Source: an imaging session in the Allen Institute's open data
# Somatostatin cells that answer more strongly when the mouse runs

A mouse sits on a wheel while the same photograph flashes in front of it again and again. A group of inhibitory neurons in its primary visual cortex responds only weakly. Then the mouse starts to run, and by the next flash the same cells are answering the same photograph nearly four times as strongly. When it stops, they fall quiet again, faster than its pupil shrinks. Running in front of a blank screen does very little to them. Movement amplifies their response to what the mouse sees.

These are somatostatin (Sst) interneurons, and this session held two further surprises about them. They disagree about what is new: when the picture changes, eight cells weaken for a single flash, while three strengthen and take about three seconds to settle. And the flashed pictures usually leave much of their range unused. A short film at the end drove the typical cell three to four times higher than its favourite picture had shortly before.

## The cells and the experiment

From other work, Sst cells are known to inhibit mainly the dendrites of excitatory pyramidal neurons. They collect excitation from many pyramidal cells nearby, through synapses that strengthen during sustained firing, and they favour large stimuli. They also inhibit, and are inhibited by, a second class of interneuron, the VIP cells. Sst activity is therefore usually read as feedback, a brake applied in proportion to how busy the surrounding cortex is.

This Allen Brain Observatory session followed 21 Sst cells 275 µm below the surface of primary visual cortex, probably deep in layer 2/3, in one six-month-old male mouse. The cells carried the calcium indicator GCaMP6f and were imaged 31 times a second. Responses below are percentage rises in fluorescence, with the glow of the surrounding tissue removed. They are measured against a bright background, so they understate the change within each cell. Fluorescence is not proportional to spiking, so a fourfold response need not mean four times as many spikes.

The mouse had been trained to lick when a repeating picture changed. On this day the spout was withdrawn and there was no reward. The eight pictures were fairly new to it, having appeared in only two earlier sessions. For an hour, a picture came on for 250 ms every 750 ms. It changed 352 times and was left out 173 times. Five minutes of grey screen came before and after, followed by ten showings of a 30-second film. The mouse alternated freely between running (65% of flashes) and sitting still (31%), so every picture was seen many times in both states.

## 1. Running multiplies the visual response about fourfold

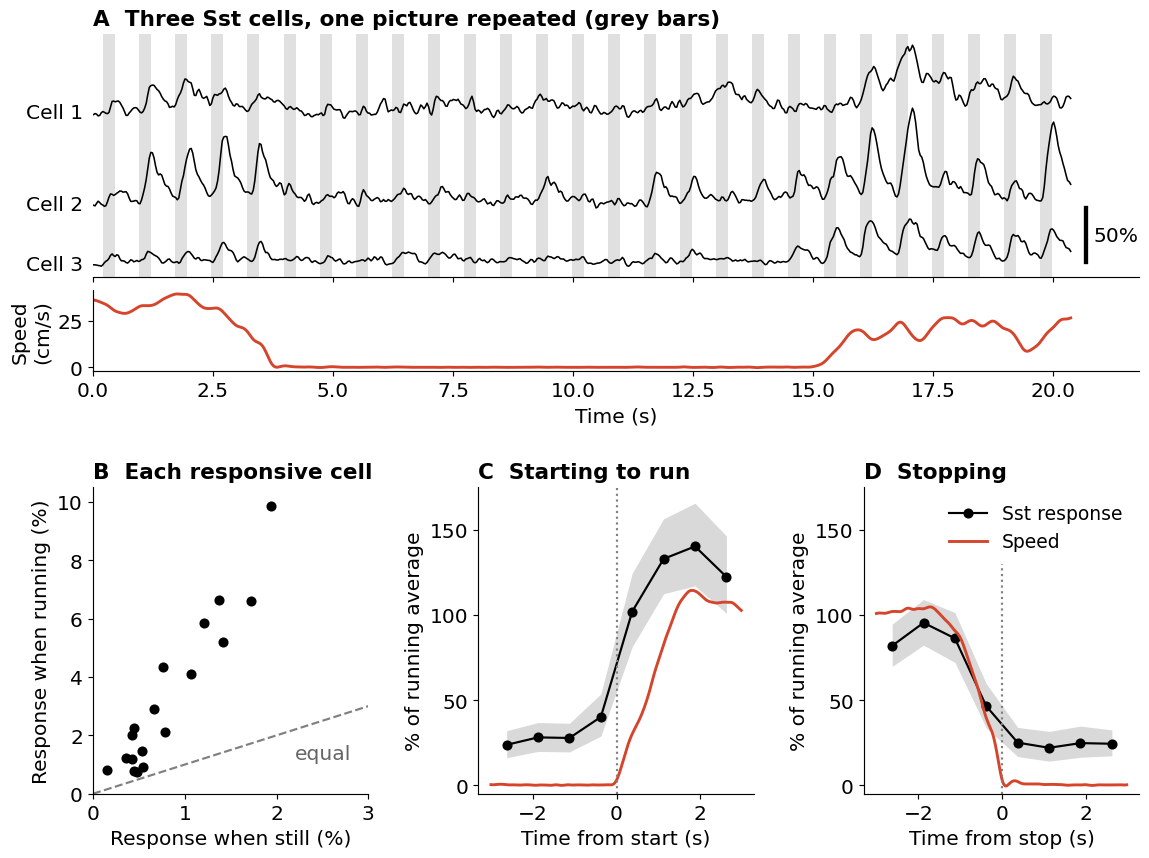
Eighteen of the 21 cells responded to at least one picture. Their average response to a flash was 0.82% in the still mouse and 3.2% in the running mouse, a factor of 3.9 (95% interval 3.3 to 4.6). Panel A shows three cells through one pause in running. All 18 responded more during running (panel B), at least 15 of them beyond what chance timing would give. Speed mattered less than moving at all: the response was already 2.0% at 1 to 5 cm/s, speeds seen mostly as runs began or ended, and it reached 3.7% above 35 cm/s.

Running did little without a stimulus. On the grey screen it raised average fluorescence by 0.3 percentage points, compared with 2.4 points during the pictures. About two thirds of the 21 cells had no detectable calcium event in more than nine minutes of grey screen, although the mouse ran for 81% of that time. Slow, steady firing could have gone unseen.

The gain was not a product of brain movement, gaze or slow drift. It stayed between 3.5 and 4.9 among flashes matched for image displacement, eye position or time in the session. It was also 4.0 among flashes matched for pupil size, the usual sign of arousal. Arousal may still matter at the drowsy extreme, because the still response fell to about 0.5% when the pupil was smallest.

The direction of this effect is known. An influential model holds that running excites VIP cells, which silence Sst cells and so release pyramidal neurons. That account holds best in darkness. With visual stimulation, running increases Sst activity (Pakan et al., 2016), especially for large stimuli (Dipoppa et al., 2018). The present cells clearly belong to the second regime. Probably running strengthens the visual responses of pyramidal neurons, and Sst cells, resting well below threshold and summing many such inputs, turn a moderate increase into a large one.

## 2. The gain switches within a single flash

Across 68 starts from rest, the cells changed state faster than the mouse gathered speed (panel C above). About a second before a start, they gave 28% of their average running response, and just before it 40%, too small a rise to establish that they anticipate the movement. In the first 0.75 s after the start they gave 102%, when the wheel had reached only 7 cm/s, about a quarter of its usual speed. They then overshot to 140% and relaxed to the running average after about three seconds.

Across 76 stops, the response fell as the mouse slowed (panel D). In the last 0.75 s of a run, with the wheel still turning at 10 cm/s, it had dropped to 46%. Just after the stop it was 25%, already back at its resting level, while the pupil had done less than half of its shrinking.

The cells are more than speedometers. At the same speed of 12 to 13 cm/s, they gave 113% of their running average if the mouse was accelerating and 73% if it was slowing down.

This timing suggests a fast signal that is strongest as movement begins. Input from motor areas and acetylcholine from the basal forebrain are candidates, and both are guesses. A quick change in arousal would fit too, because the pupil trails the brain's arousal signals by up to about a second (Reimer et al., 2016).

## 3. A change of picture splits the cells in two

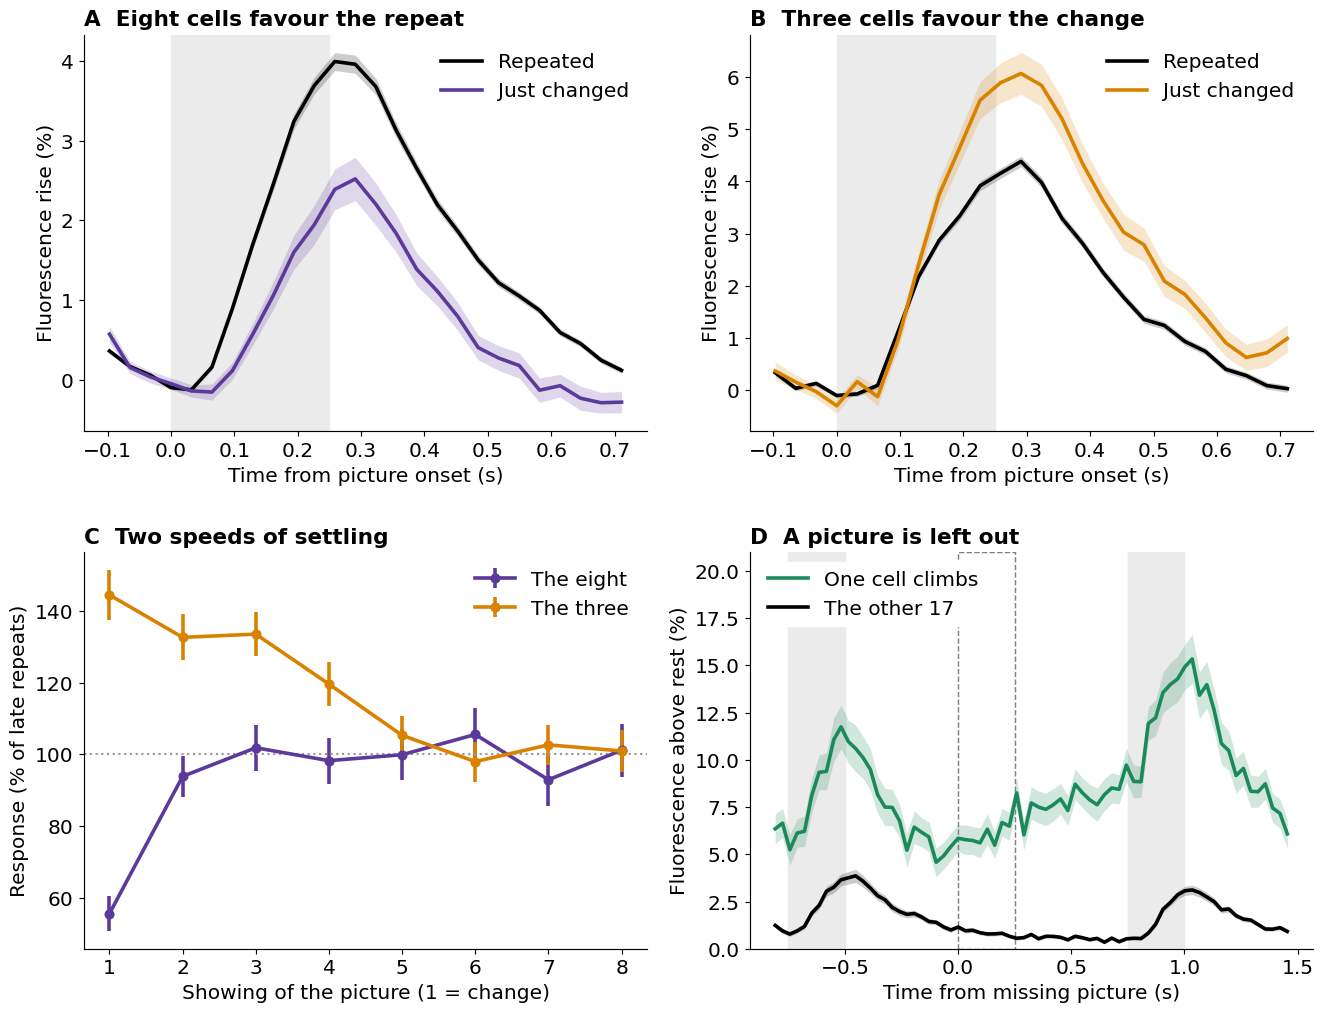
Cortical neurons commonly respond most to a new stimulus and less as it repeats. Eight of the 18 responsive cells did the reverse. Their response to a just-changed picture was only 56% of their response to the same picture from its fifth showing onward, and it rose about 30 ms later (panel A). Three cells responded more to the change, at 145% (panel B). The other seven had no clear bias. These were stable traits: cells sorted on the first half hour gave 57% and 154% in the second.

The two groups also kept different time (panel C). The eight were back to 94% on the second showing, so one exposure 750 ms earlier was enough to restore them. The three declined gradually, through 133%, 134% and 120%, and reached 105% on the fifth showing.

Behaviour offers an obvious rival explanation. Although no reward was available, the running mouse braked after a change, losing 8 cm/s compared with 1.5 cm/s after a repeat. This reaction faded from 13 cm/s in the first quarter hour to almost nothing in the last. Since slowing lowers the gain, braking might have weakened the eight cells. But the split remained on the 80 changes at which the mouse kept its pace (61% and 143%), and when it was sitting still (52% and 133%).

One result warns against concluding that a change reduces Sst inhibition overall. The faint glow between the cell bodies, presumably from Sst axons, dendrites and out-of-focus cells, responded 48% more to changes than to repeats. With that glow left in, the two groups still differed (66% and 161%), but the average of all 18 cells moved from 81% to 95%, close to no effect. The split is firm, and its net effect on the cortex is unknown.

Other work has found both depressing and sensitizing Sst cells in visual cortex (Heintz et al., 2022), and has shown that Sst cells come to favour familiar stimuli over days (Hayden et al., 2021). The different time courses here point to two mechanisms. The three cells may simply inherit the adaptation of their excitatory inputs. The eight may be briefly inhibited by VIP cells, which in this task are driven by pictures the mouse was not trained on (Garrett et al., 2020). Alternatively, they may need priming by a previous flash: they gave only 75% of their usual running response after a skipped flash, when the picture had not changed at all. Such priming could lie in their synapses or partly in the indicator, which brightens more readily when calcium is left over from the last response.

## 4. A missing picture leaves nearly all the cells quiet

When a flash was left out, 17 of the 18 cells showed no reliable rise, and most simply continued to fade from the previous picture (panel D above). The end of the whole hour of pictures likewise brought no burst, only a decline to rest. These cells gave no shared signal that an expectation had been broken.

One cell climbed steadily through the gap, by 2.7 percentage points, whether the mouse was running or still. It was unusual in other ways too. It was one of the three that favoured changes, and it produced half of all the calcium events detected on the grey screen.

Ramps during omissions are known in VIP cells (Garrett et al., 2020), but a ramp need not be a prediction. In passively viewing mice, such ramps can reflect relaxation from the previous stimulus (Huang et al., 2026). The simplest guess is that this cell is inhibited after each flash and rebounds when the next fails to arrive. It climbed above its level on the grey screen, so it did more than return to rest. It may belong to a different Sst subtype.

## 5. A film recruits the cells more strongly than any picture

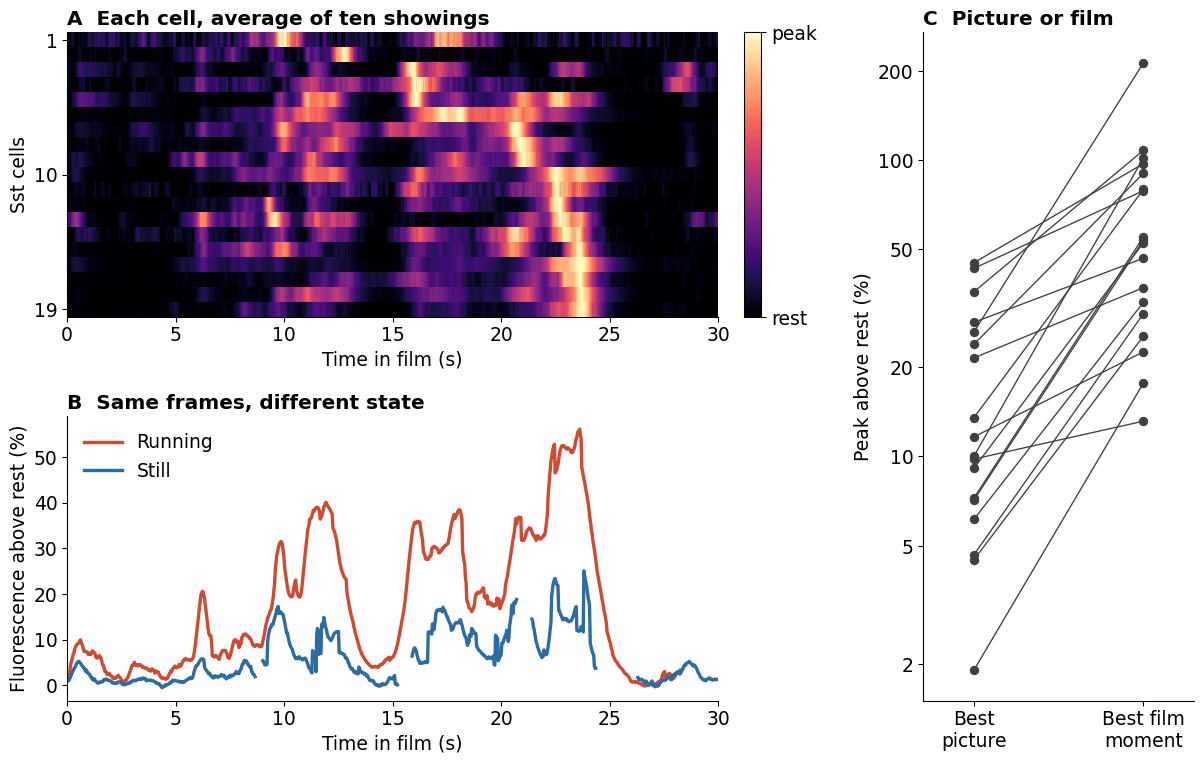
Every one of the 18 cells reached a higher peak during the film than for its best picture seen while running (panel C). The median peak was 53% compared with 11%, and the median cell gained a factor of 5.5. Part of that is drift, because many cells' signals grew through the session. Against pictures from the last quarter hour, the factor was between three and four. Average fluorescence over the whole film was 12.4% above rest, compared with 2.8% over that last quarter hour. One further cell, which had ignored all eight pictures, responded repeatably to one moment of the film.

The cells tended to rise and fall together (panel A). Thirteen of the 18 had their peak in the same stretch, between 20.5 and 24 seconds. The population average reached 42% there and then dropped below 1% about three seconds later, even though the mouse was running half the time during that lull. Each cell repeated its own pattern well, with a median correlation of 0.61 between single showings.

Running again set the scale. The same frames evoked 2.9 times as much activity on showings when the mouse ran as on showings when it sat (panel B). Yet the cells did not require movement. They were about as active when the mouse sat through the film as when it ran through the late pictures. More running cannot explain the film's advantage, because the mouse ran slightly less than during the late pictures, 45% of the time compared with 51%. Its pupil was 13% wider, however, so arousal may contribute.

Much of the advantage built up over time. The typical cell's steepest quarter-second rise during the film was at most about twice its rise to its best picture. Sustained, moving input is what the strengthening synapses onto Sst cells should favour, and a quarter-second flash may end before they reach full effect. Calcium also accumulates during long responses, so the difference in firing is probably smaller than the difference in fluorescence. This session cannot separate motion, duration and content. It does show that flashed pictures alone would underestimate what these cells can do.

## 6. Each cell has its own pictures and keeps them

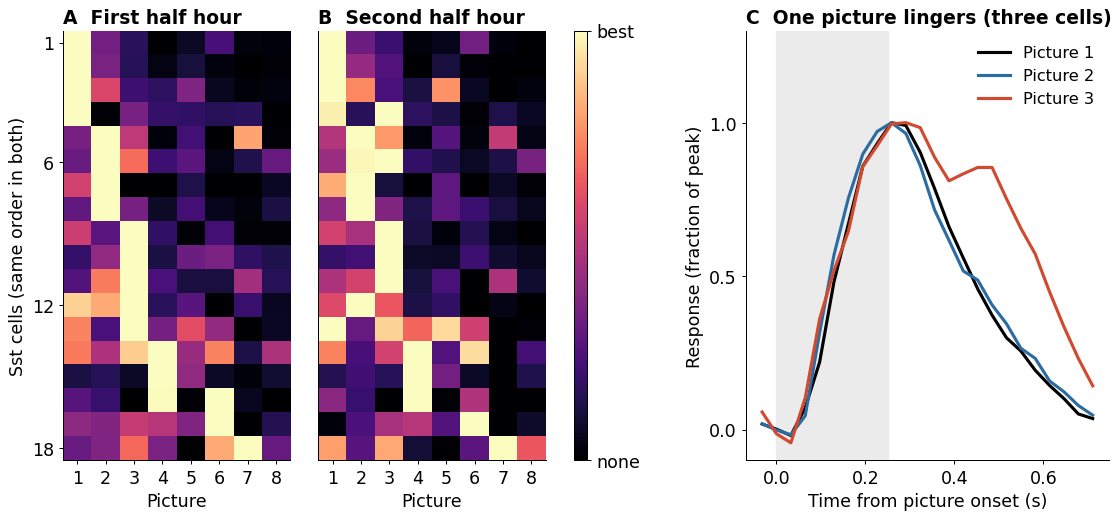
For cells that pool many inputs, these were selective. The median cell responded at more than half its maximum to only two of the eight pictures. Preferences overlapped, since three pictures were the favourites of 13 of the 18 cells, and the best picture drove the population about eleven times as strongly as the worst. Yet the tuning of two cells typically correlated at only 0.26, and close neighbours were no more alike than distant pairs.

The 18 cells together identified which picture was on the screen on 73% of single flashes during running, where chance is 12.5%. In the still mouse they managed 34%. Running therefore makes the Sst calcium signal much more informative about the scene, as well as larger.

Preferences held through the hour (panels A and B). Tuning in the two half hours had a median correlation of 0.93, close to the 0.96 between interleaved stretches of the session, and 13 cells kept the same favourite. Response size was less steady, ranging from about half to four times its early value by the last quarter hour. Those shifts closely followed each cell's resting brightness (rank correlation 0.85), so they most likely reflect cells drifting into and out of focus. They are not evidence that the pictures were being learned.

Each cell probably samples a particular, stable set of pyramidal neurons, while the shared favourites are pictures that strongly drive this patch of cortex. If so, each scene calls up its own pattern of dendritic inhibition.

## 7. Timing depends on the picture as well as on the cell

For its best picture, the median cell began to rise at about 95 ms, was halfway up at 138 ms and peaked at about 280 ms, just after the picture had gone. Halfway times ranged from 106 to 186 ms across cells, and their order was moderately repeatable between half hours. Some cells were consistently early or late. But a single cell typically differed by about 20 ms from one picture to another, and by as much as 80 ms, so the order was not fixed.

The end of the response also depended on the picture. A quarter of a second after its best picture vanished, the typical cell had fallen to 41% of its peak. But one picture produced a second shoulder of activity in three cells, holding them at 71 to 86% of peak at that moment (panel C above). The same cells decayed faster after other pictures, so slow calcium clearance cannot be the cause. One additional cell gave a weak response only in the gap after certain pictures.

A likely explanation is that these cells receive input from neurons that respond when a particular pattern disappears. For some scenes, Sst inhibition may then bridge much of the blank interval between flashes.

## What this says about the circuit

In this mouse, Sst activity behaved roughly like a product of two things. The scene decided which cells were active, and locomotion scaled their responses, switching in under a second. Recent history made a smaller adjustment whose sign differed from cell to cell. If the calcium signals reflect inhibition delivered to dendrites, that inhibition is weak while the animal sits before brief, static pictures and strongest when it moves while watching a moving scene. A plausible purpose is to restrain pyramidal neurons just when their input is greatest.

That purpose remains a guess, because no pyramidal or VIP cells were recorded and nothing was manipulated. The numbers come from 21 cells in one plane on one day. They cannot show whether the division between repeat-favouring and change-favouring cells depends on the pictures being fairly new, or on the absence of reward.

